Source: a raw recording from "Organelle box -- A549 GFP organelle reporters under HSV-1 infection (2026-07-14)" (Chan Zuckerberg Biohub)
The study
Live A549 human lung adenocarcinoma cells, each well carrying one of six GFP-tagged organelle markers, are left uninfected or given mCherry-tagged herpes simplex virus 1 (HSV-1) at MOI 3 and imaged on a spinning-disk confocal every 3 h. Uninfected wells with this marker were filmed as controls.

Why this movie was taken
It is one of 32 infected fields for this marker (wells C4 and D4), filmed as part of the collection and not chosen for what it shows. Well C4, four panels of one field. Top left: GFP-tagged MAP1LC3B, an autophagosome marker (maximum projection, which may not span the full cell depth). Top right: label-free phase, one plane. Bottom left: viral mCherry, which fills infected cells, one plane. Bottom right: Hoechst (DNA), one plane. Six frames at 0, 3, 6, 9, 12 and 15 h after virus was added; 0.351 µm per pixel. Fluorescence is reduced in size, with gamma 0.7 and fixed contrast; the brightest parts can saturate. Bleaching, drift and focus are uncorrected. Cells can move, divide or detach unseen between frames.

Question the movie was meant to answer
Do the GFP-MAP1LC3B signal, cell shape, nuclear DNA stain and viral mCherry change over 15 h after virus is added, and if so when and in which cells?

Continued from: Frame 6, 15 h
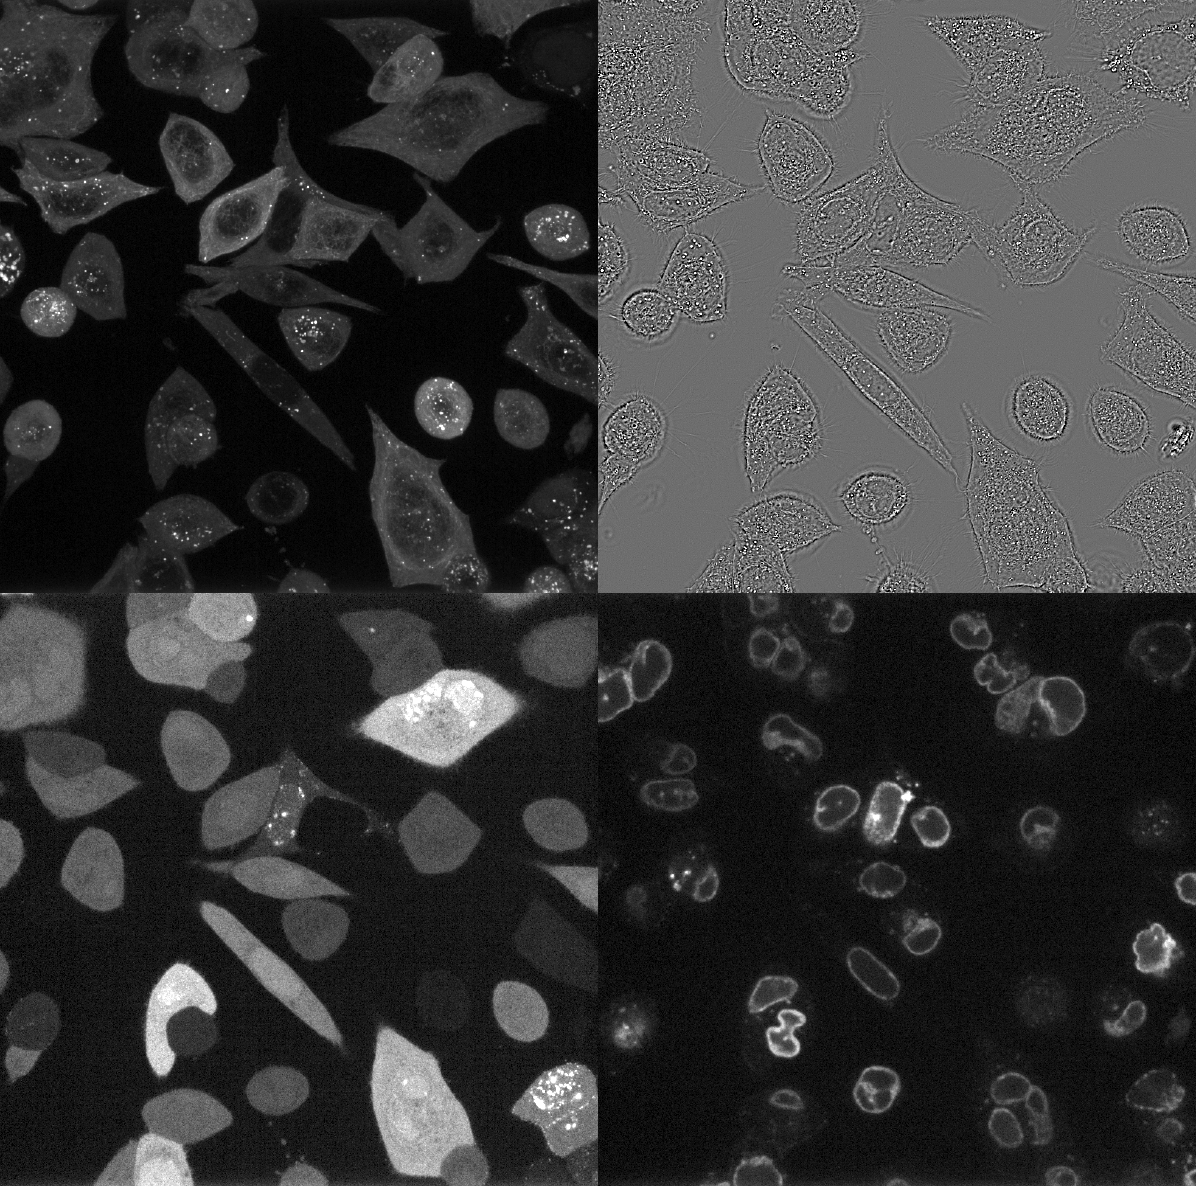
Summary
HSV-1 uses the host nucleus to transcribe and copy its genome, while LC3B-marked autophagosomes can capture cytoplasm for degradation. At 0 h the A549 cells were spread, with mostly diffuse LC3B, basal puncta and textured chromatin. Some cells loosened at 3 h, many nuclei looked smoother, and one cell held condensed DNA, probably in mitosis. By 6 h many had contracted, although only a few expressed mCherry weakly. By 9 h expression was widespread but uneven, and many nuclei had sharp chromatin rims and emptier interiors, consistent with replication compartments. From 12 to 15 h expression deepened and several rounded cells re-spread, while LC3B puncta thinned in some positive cells but persisted or increased in others. Two positive outlines held more than one nucleus, perhaps by fusion.

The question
Largely yes. Viral mCherry clearly rises: absent at 0 and 3 h, weak in a few cells at 6 h, in many by 9 h and stronger at 12 and 15 h. Chromatin shifts toward the nuclear rim from 3 h, clearly by 9 h, in most positive cells and some dim ones; three uninfected fields show no such early shift. Contraction begins at 3 h and is widespread at 6 and 9 h without tracking mCherry. Cell cover falls from about 80% to 42% of the field and does not recover, though single cells re-spread. Two other infected fields also shrink, while uninfected cells spread and divide, so the shape and chromatin changes go with infection. LC3B is less clear. Bright puncta crowd together as cells shrink, and from 0 to 9 h their total falls only slightly here but by about 25 to 60% in uninfected fields, so infected cells may retain them before cells diverge. Without a flux measurement, autophagosome formation cannot be separated from clearance. In other cell types HSV-1 slightly lowered autophagy or left it unchanged (PMC4403807).

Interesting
1. Contraction preceded mCherry in some cells, and several re-spread as expression rose. Early infection may transiently weaken adhesion; later, the viral pUL7-pUL51 complex, which stabilises focal adhesions in other cells (PMC5215335), could help re-spreading. Uninfected fields make imaging stress unlikely, but not an effect of the inoculum. The sequence is fairly certain, its cause is not. Compare UV-inactivated virus and a pUL51 deletion at shorter intervals.

2. The flattened central cell has a rimmed, hollow nucleus at 12 and 15 h without clear mCherry. It may be replicating virus with delayed or lost reporter expression, or have chromatin altered by stress. I am moderately sure of the pattern, unsure of its meaning. Stain for ICP4 and ICP8, and label new viral DNA.

3. One central low-LC3B cell shows mCherry specks over and around a bright nucleus from 9 to 15 h, rather than filling evenly. They could be nuclear viral assemblies, protein aggregates or lysosomal material. Uninfected fields show no such specks, so ordinary autofluorescence is unlikely. The pattern is clear, but its location is uncertain in one plane. Take z-stacks with capsid, nuclear-envelope and lysosome markers.

